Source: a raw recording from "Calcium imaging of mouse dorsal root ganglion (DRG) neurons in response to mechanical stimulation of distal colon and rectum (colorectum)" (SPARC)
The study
The authors image DRGs ex vivo, still connected to the colorectum, to characterise how colorectal afferents respond to mechanical and chemical stimuli and where their cell bodies lie in thoracolumbar and lumbosacral ganglia.

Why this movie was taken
It is one of many recordings across ganglia, mice and stimuli, not chosen for its content. It shows the L1 DRG of mouse 20200623 (male, 17.2 weeks, saline group). VGLUT2 sensory neurons express GCaMP6f (brighter when calcium rises); widefield. The stimulus, inferred from the file name, is probably graded colorectal distension (15 to 60 mmHg); onset times are not recorded. Only a small share of a ganglion's neurons serve the colon. Top: fluorescence as deposited, reduced in size. Bottom: same field, aligned, each spot's rise over its baseline relative to its surroundings (black none, white 4%), lightly smoothed in space and time. It hides field-wide changes; focus shifts, movement or debris can light it up, and rings or crescents during shifts are probably dust. 175 frames, one in 12 of 2100, about 35 s (timing from this mouse's other recordings); brief events can be missed. Scale unknown.

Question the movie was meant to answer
Do any neurons in this ganglion change their calcium signal during the recording, and if so where and when?

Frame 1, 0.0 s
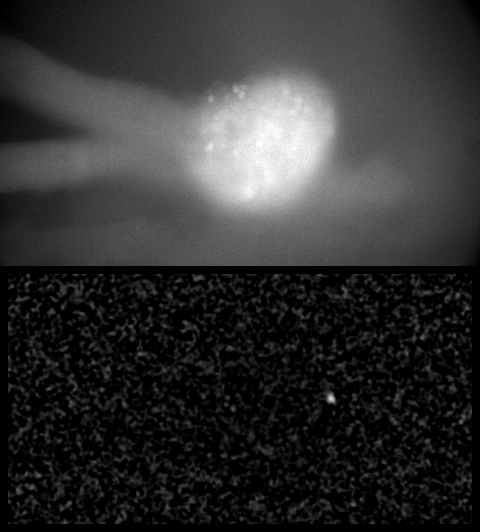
The L1 ganglion houses the cell bodies of sensory neurons whose single axon splits, one branch running to a peripheral target and the other to the spinal cord. Here the somata pack into the bright oval, and two dimmer nerve trunks join it on one side, possibly the dorsal and ventral roots. A fainter strand leaves the opposite end, perhaps toward the periphery.

In colonic afferents generally, stretch of the gut wall opens mechanosensitive channels in the endings, and spikes travel centrally. When they invade the soma, voltage-gated calcium channels open and GCaMP6f brightens, so the soma reports firing that began in the colon. Probable graded distension would test which few VGLUT2 neurons respond, and at what pressure.

Most of the ganglion is at baseline. The individual somata that stand out, mainly along the margin near the trunks, differ in resting brightness, which reflects indicator level, depth and resting calcium rather than activity. One compact, soma-sized spot at the ganglion's edge, opposite the trunks, is already above its own baseline. It is probably a neuron with raised calcium, either spontaneously active or already driven, though a small shift at this steep bright edge could mimic it. Whether it decays like a calcium transient will help decide.

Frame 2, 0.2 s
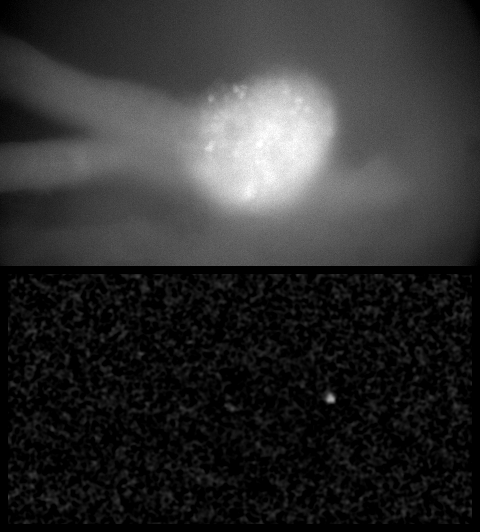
The neuron at the ganglion's far edge keeps its calcium above baseline: the same compact, soma-sized spot persists in the same place, perhaps slightly weaker than before. That is compatible with a calcium transient near its peak or early in its decline. In neurons generally, GCaMP6f signals take some hundreds of milliseconds or longer to fall, because calcium must be pumped out or buffered and then leave the indicator. A fifth of a second is therefore too short to tell a decay from a plateau sustained by continued firing. Its persistence makes a one-frame flicker less likely, but the display is smoothed over time and a lasting edge shift is still possible.

No other soma clearly joins it. A very faint patch inside the ganglion toward the trunks is too close to the background flicker to count as a response. So far there is no sign of a recruited group of afferents, such as effective distension might produce.

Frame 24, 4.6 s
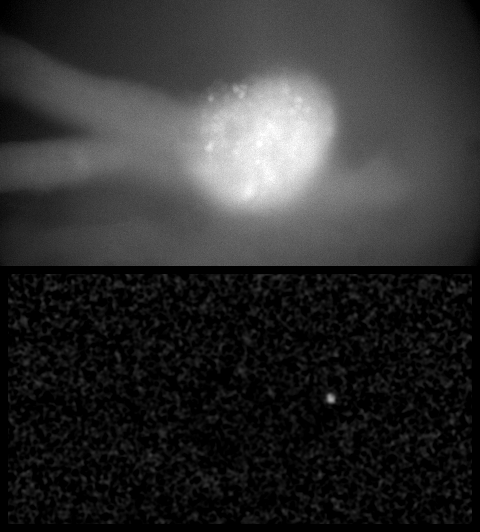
The neuron at the ganglion's far edge holds its calcium about 4.5% above baseline for more than four seconds, with its soma-sized signal staying in place and showing no clear decline. A brief burst would normally have begun to fade by now, since GCaMP6f in DRG somata usually returns to baseline within one to two seconds of a spike [PMC6513768], so this favours a plateau over the early decay I considered before. Continued spiking probably keeps reopening voltage-gated calcium channels in the soma, balancing pumping and buffering. The steadiness alone also fits a small lasting shift at this bright edge, although the signal stays round and compact and the rest of the margin does not light up with it.

The faint patch toward the trunks fades and returns: it is weak again around 1.8 s, strongest at 2.8 s at about 1.3%, and lost by 4.6 s. Its repeated return to one place could mean a small calcium rise in a deep or dim soma, but its outline keeps changing and it stays close to the flicker, so it does not count as a clear response. No other soma rises, which leaves one tonically raised cell rather than a recruited group. Without a visible onset or a known stimulus time, its activity cannot be tied to the colon.

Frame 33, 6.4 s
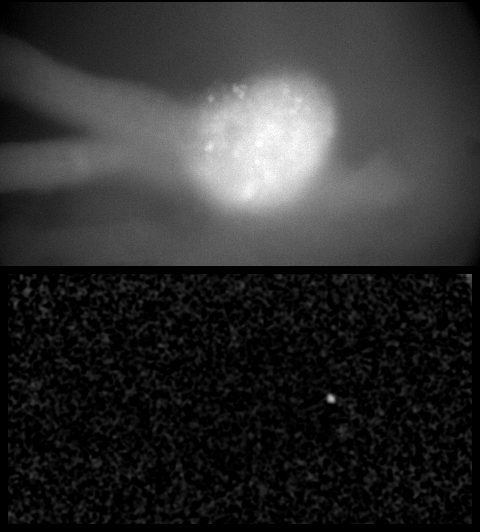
The neuron at the ganglion's far edge still holds its calcium above baseline, now for more than six seconds, with its signal staying compact and showing no steady decline. This extends the plateau without revealing its cause. Continued firing probably still balances calcium removal, but separate spikes or bursts cannot be resolved here, and a lasting edge offset would look similar.

No second neuron has convincingly joined it. A very faint, diffuse patch appears at the last moment near where the presumed peripheral strand leaves the ganglion, but it barely exceeds the background flicker and lacks the outline of a soma. It would have to persist or strengthen before it could suggest activity. The rest of the ganglion and both trunks stay at baseline, so this interval shows no recruitment of other neurons, whether because no effective stimulus has arrived or because few cells here serve the colon.

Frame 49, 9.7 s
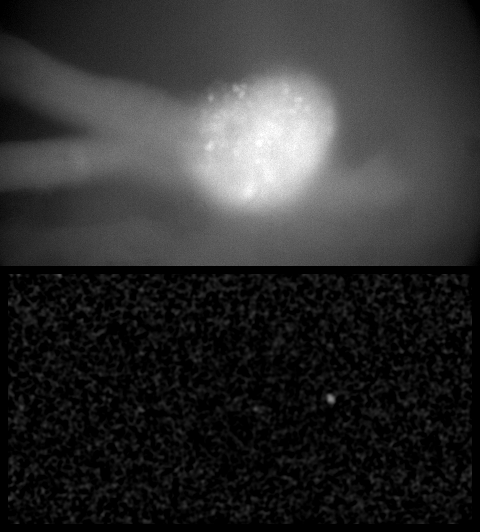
A second neuron, in the middle of the ganglion, probably fires a brief burst here. Its soma-sized signal is absent at 8.0 s, clear at 8.6 s, weaker at 9.1 s and barely above background at 9.7 s, and it lies at or next to a soma that already stands out at rest. A quick rise followed by a decline over about a second is what a short calcium entry through voltage-gated channels, then clearance, would produce in GCaMP6f. The event is small and the display is smoothed in time, so the number of spikes and the exact kinetics cannot be read.

The edge neuron stays raised throughout, ending somewhat weaker than at 6.4 s, which may be slow decline or fluctuation. The contrast suggests sustained drive or an edge offset in one cell and a transient in the other. The faint patch near the presumed peripheral strand has vanished, so it was probably noise. One brief event with no known stimulus time could be spontaneous and does not show colonic input.

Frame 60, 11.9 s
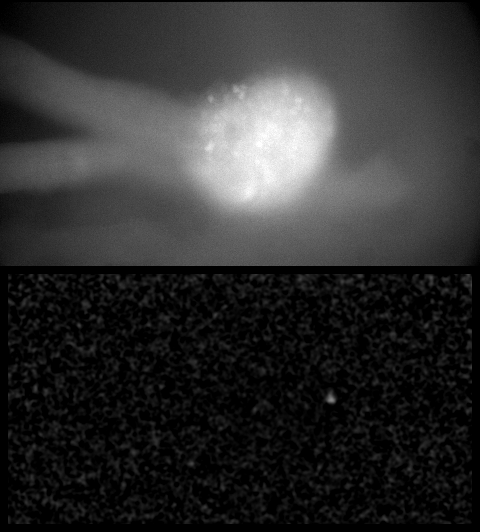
The mid-ganglion neuron returns to baseline, but not smoothly. Its signal rises slightly again at 9.9 to 10.1 s, then fades through 10.5 s and is near the background by 10.9 to 11.3 s. The whole episode therefore lasts nearer two and a half seconds. The bump could be a few late spikes letting more calcium in, though a small tissue shift at about the same moment could also make it, because the cell lies at or next to a soma that is bright at rest.

The neuron at the far edge starts to lose calcium. From a plateau of about 4.5% above baseline it has dropped to about 3.2% by 10 to 11 s, then partly recovers to about 3.6% from 11.4 s. A fall and partial recovery fit firing that slows and picks up again better than a fixed edge offset. In the last half second its signal also changes from a compact spot to a tapered one. A soma filled with calcium should not change outline this way, so a slight tissue shift at the bright margin probably adds to it.

A faint spot just inside the edge neuron at 10.3 s lasts about half a second and cannot be told from flicker. No other soma rises convincingly, so there is still no recruited group of afferents.

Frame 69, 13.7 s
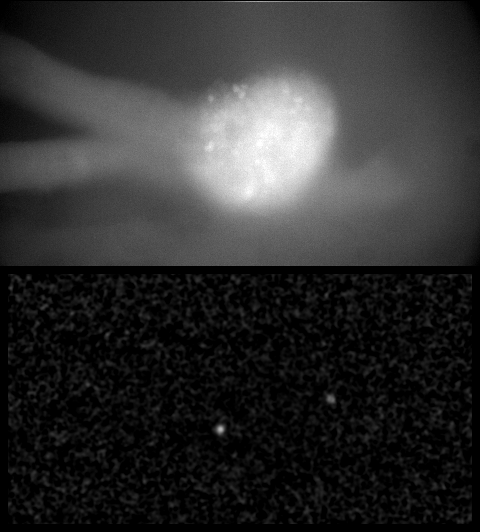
A third neuron raises its calcium, and unlike the mid-ganglion cell it keeps climbing. This soma lies inside the half of the ganglion facing the trunks. It shows at most a trace at 12.1 s, is clear by 12.5 s, and strengthens to its brightest at 13.3 to 13.7 s without yet falling. One brief burst would normally peak sooner, so repeated spikes are probably adding calcium faster than it is cleared, although smoothing in time stretches the onset. The signal is compact, away from the steep outer edge and alone in its surroundings, which makes a tissue shift unlikely.

The far-edge neuron remains above baseline but is weaker by 13.7 s, and its tapered outline has become rounder again, so the shape change was temporary. The mid-ganglion neuron stays quiet.

A sustained onset is what a distension-driven afferent might show, but ongoing spontaneous firing would look the same, and the lack of other clear onsets gives no sign of group recruitment.

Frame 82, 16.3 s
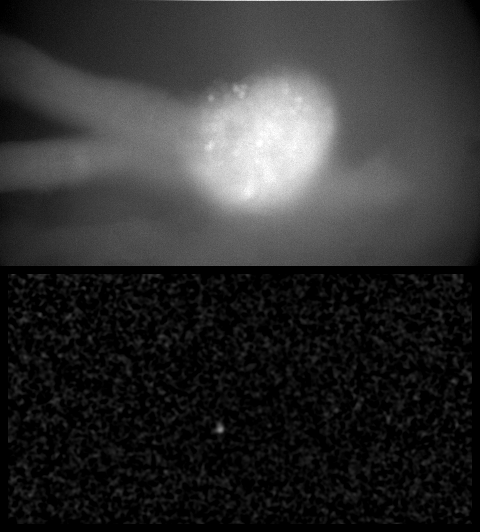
The far-edge neuron comes almost back to baseline, ending a rise that had lasted since the recording began. Its signal is about 2.9% above baseline near 13.5 s, holds near 2.2% from 14.1 to 15.2 s, and is down to about 1%, barely above the background, by 15.9 to 16.3 s. Together with the drop that began near 8.7 s, the fall takes about seven seconds and goes in steps. After spikes stop, GCaMP6f in DRG somata usually clears in one to two seconds [PMC6513768], so firing probably slowed in stages rather than stopping at once. The gradual, stepped loss from a round spot argues against a fixed edge offset, though tissue relaxing back cannot be fully excluded.

The third neuron, facing the trunks, keeps its calcium high until 14.9 s and then starts to weaken, but stays clearly raised at 16.3 s. Continued, slowing firing probably sustains it. Its outline turns uneven at 16.3 s as the field shifts slightly, so that shape is not a calcium change.

One cell is nearly silent while the other is still well raised, so the two do not follow one shared time course, and no further soma joins them.

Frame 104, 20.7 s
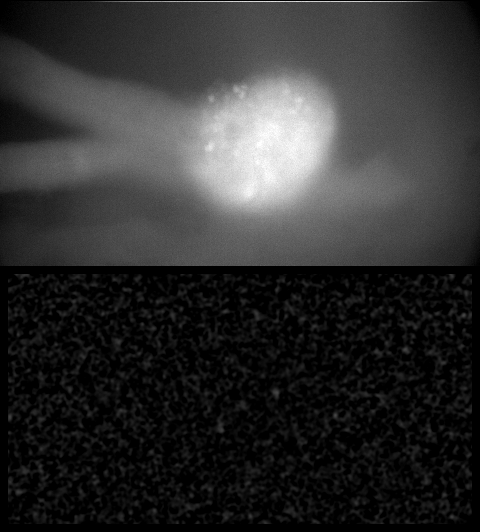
The third neuron, in the half facing the trunks, returns to baseline and then begins a weak new rise. It is still clear at 17.1 s, weaker at 17.7 s, faint from 18.5 to 19.3 s and not distinguishable at 19.9 s. At 20.7 s a weak signal is back at the same soma, probably a few renewed spikes. Its outline is rounder again by 17.1 s, so the earlier unevenness was temporary.

Counting from 14.9 s, the fall takes nearly five seconds, longer than the one to two seconds in which GCaMP6f in DRG somata usually clears [PMC6513768]. Firing probably tapered off rather than stopping at once, although a larger calcium load after a longer burst would also clear more slowly.

A neuron in the central ganglion also starts to raise its calcium slightly. After faint flickers near 17.2 and 18.5 s that cannot be counted, a soma-sized spot reaches about 1.5% above baseline at 20.5 to 20.7 s. It lies well away from the mid-ganglion cell that burst at 8.6 s, so it is a different soma. The far-edge neuron loses its last trace by about 18 s. Two weak rises close in time are still far from a recruited group of afferents.

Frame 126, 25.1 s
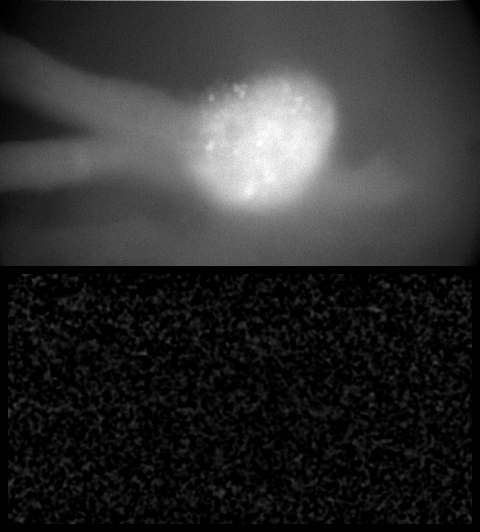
Two neurons give weak, brief calcium rises before the ganglion falls quiet. The central neuron's faint signal dips at 21.1 s, returns at 21.7 to 22.1 s in the same place and fades by about 23 s. The third neuron, facing the trunks, is weakly raised again at 20.9 to 21.3 s and sinks back over the next second or two. Both reach only about 1.3 to 1.5% above baseline, roughly a third of the third cell's earlier peak, which fits a few spikes rather than sustained firing. They fall at one soma's position each, and somata that are bright at rest do not brighten with them, so a tissue shift is unlikely; their small size still leaves some doubt. The two rises overlap in part, but the central cell repeats while the third does not, so a shared drive is not shown.

From about 23 to 25.1 s no neuron is convincingly raised. Faint flecks near the far margin come and go without holding a soma-like shape. The thin streaks at 25.1 s lie outside the ganglion or over a trunk, where there are no cell bodies of this kind to report firing, and probably come from a slight shift.

The resting somata stay visible, so loss of focus is unlikely to explain the quiet. Without stimulus times, the lull could mean low colonic drive or simply no responsive cells here.

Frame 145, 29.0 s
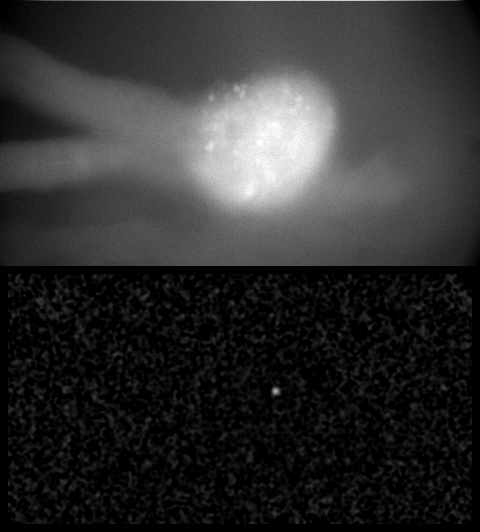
The central neuron raises its calcium strongly and ends the lull. Its signal is absent at 27.0 s, detectable by 27.6 to 27.8 s, clear at 28.4 s and slightly stronger at 29.0 s, at about 3% above baseline, with no decline yet. A rise lasting over a second suggests repeated spikes adding calcium faster than the soma clears it, although smoothing in time also slows the apparent onset. The signal is round, fixed in place and away from the ganglion's steep edge, with nothing similar around it, so a tissue shift is unlikely.

This is the soma that gave the weak rises between 20.3 and 22.3 s, so a cell that had fired only a little now fires persistently. It is not the mid-ganglion neuron of 8.6 s, which lies several soma diameters away.

Before this, from 25.6 to 26.4 s, the third neuron facing the trunks shows another weak rise of about 1.3%, gone by about 27 s. It returns to the same soma as the earlier ones, so a few further spikes are more likely than noise, though the field shifts slightly around this time. The two rises do not overlap, and no other neuron joins in, so this remains isolated firing, spontaneous or driven, rather than group recruitment.

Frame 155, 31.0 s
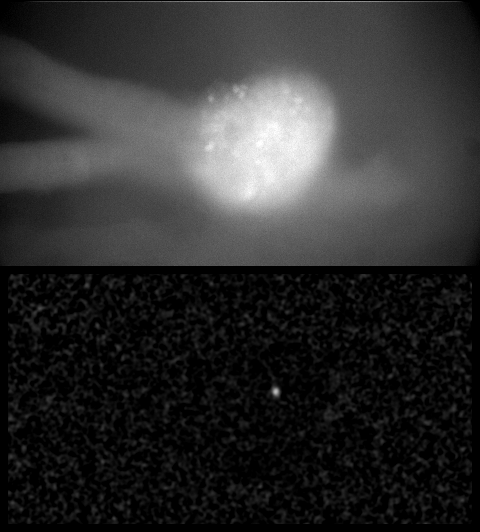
The central neuron keeps its calcium high for the whole interval, now more than three seconds after its rise was first detectable. Its signal stays in place, ends slightly brighter than at 29.0 s and shows no decline. The burst at 8.6 s was already fading within half a second, so a single short burst does not explain this rise. Repeated spikes are probably still bringing calcium into the soma about as fast as it is removed, much as suggested for the third neuron at 13.7 to 14.9 s. The spot is slightly elongated by 31.0 s, more likely from a small shift than from calcium spreading within the cell.

No other soma joins it, and the three earlier sites show no clear rise. A faint, diffuse patch near the far margin at 31.0 s lacks a soma's outline and barely exceeds the flicker. Sustained firing in one cell could reflect a maintained stimulus or spontaneous activity; without stimulus times, the movie cannot separate them.

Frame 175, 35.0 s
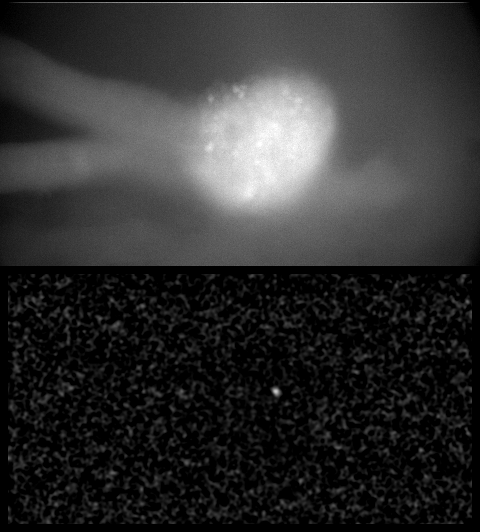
The central neuron holds its calcium above baseline until the recording ends, more than seven seconds after the rise was first detectable. Its signal stays in place near 3 to 3.6% above baseline with no sustained decline. The mid-ganglion and third cells cleared their calcium in about two to five seconds, so slow clearance alone is unlikely, and repeated spikes probably keep calcium entering this soma. The end of this episode is not recorded, so its full length is unknown.

No second soma joins it. The faint patch near the far margin comes and goes without a soma's outline. The stronger speckle at 35.0 s covers the trunks and the surroundings too, probably because less smoothing is possible at the last frame, so it is not a wave of activity.

Over the whole movie, four neurons at separate places changed their calcium. Their clear onsets came one by one, but episodes overlapped: the edge cell was still raised during the mid-ganglion burst and the third cell's rise. Main episodes lasted from about two and a half to about sixteen seconds, and the third and central cells also gave weak, brief rises. That pattern shows no group recruitment. Without stimulus times, it could be spontaneous firing or input from a few colonic afferents.

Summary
The L1 ganglion holds sensory somata whose axons link peripheral targets to the spinal cord; thoracolumbar ganglia including L1 house the splanchnic colonic afferents [PMC6288476]. When spikes reach a soma, voltage-gated calcium channels open and GCaMP6f brightens, so a local rise probably reports firing; pumping and buffering then clear the calcium. Most of the ganglion showed no detectable local change. A neuron at the far edge was already raised about 4.5% at 0.0 s, began to fall near 8.7 s, partly recovered at 11.4 s and came down in steps to about 1% by 16 s. A mid-ganglion neuron gave a brief rise of about 2% at 8.6 s, gone by about 11 s. A third neuron, facing the trunks, rose from about 12 s, was strongest at 13.3 to 14.9 s, faded by 19.9 s, and rose weakly again near 21 s and 26 s. A central neuron rose weakly between 20.3 and 22.3 s, then strongly from 27.6 s until the recording ended at 35.0 s.

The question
Yes: four neurons, at four separate places, change their calcium signal. The movie answers where and when clearly for the third neuron (clear at 13.7 s) and the central neuron (29.0 to 35.0 s), whose rises are compact and away from the edge. The edge cell (0.0 to about 16 s) is probably real too, since its signal is round and falls gradually, but its onset is missing and some tissue shift could contribute. The small rise at 8.6 s is probable. The weak rises near 21, 22 and 26 s are likely but close to the flicker; 23 to 25 s is the true lull. The movie does not show whether the colon drove any of this, and field-wide or very brief changes could be missed.

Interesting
First, main episodes ranged from about two and a half to about sixteen seconds. GCaMP6f in DRG somata usually clears one to two seconds after spiking [PMC6513768], so the long plateaus and the edge cell's stepped fall probably reflect continued, slowing firing, as in slowly adapting afferents, while the mid-ganglion cell gave a burst. I am fairly sure the durations differ, less sure why. Recording spikes electrically during imaging, with timed distension, would separate firing from clearance.

Second, the central neuron is also raised in the first frame of the next-numbered recording of this field, made for mucosal shear, and declines there over about 19 s. Its firing may have carried over, or it may recur regardless of the stimulus; the gap between the files is unknown. High calcium before a recording starts, as in the edge cell here, argues for ongoing activity or a lasting after-effect rather than a response timed to distension. Recordings without any stimulus would tell.

Third, the central and third neurons gave weak rises that partly overlapped near 21 s. This is probably coincidence. A shared input is possible, as is interaction through satellite glia: dye coupling between DRG neurons and these glia was found in 3 to 23% of neurons in mice of 8 to 24 months [PMC9916822]. At 26 s only the third cell rose, which weakens the idea. Repeated trials at full frame rate would show whether the pairing recurs; gap-junction blockers could then test coupling.

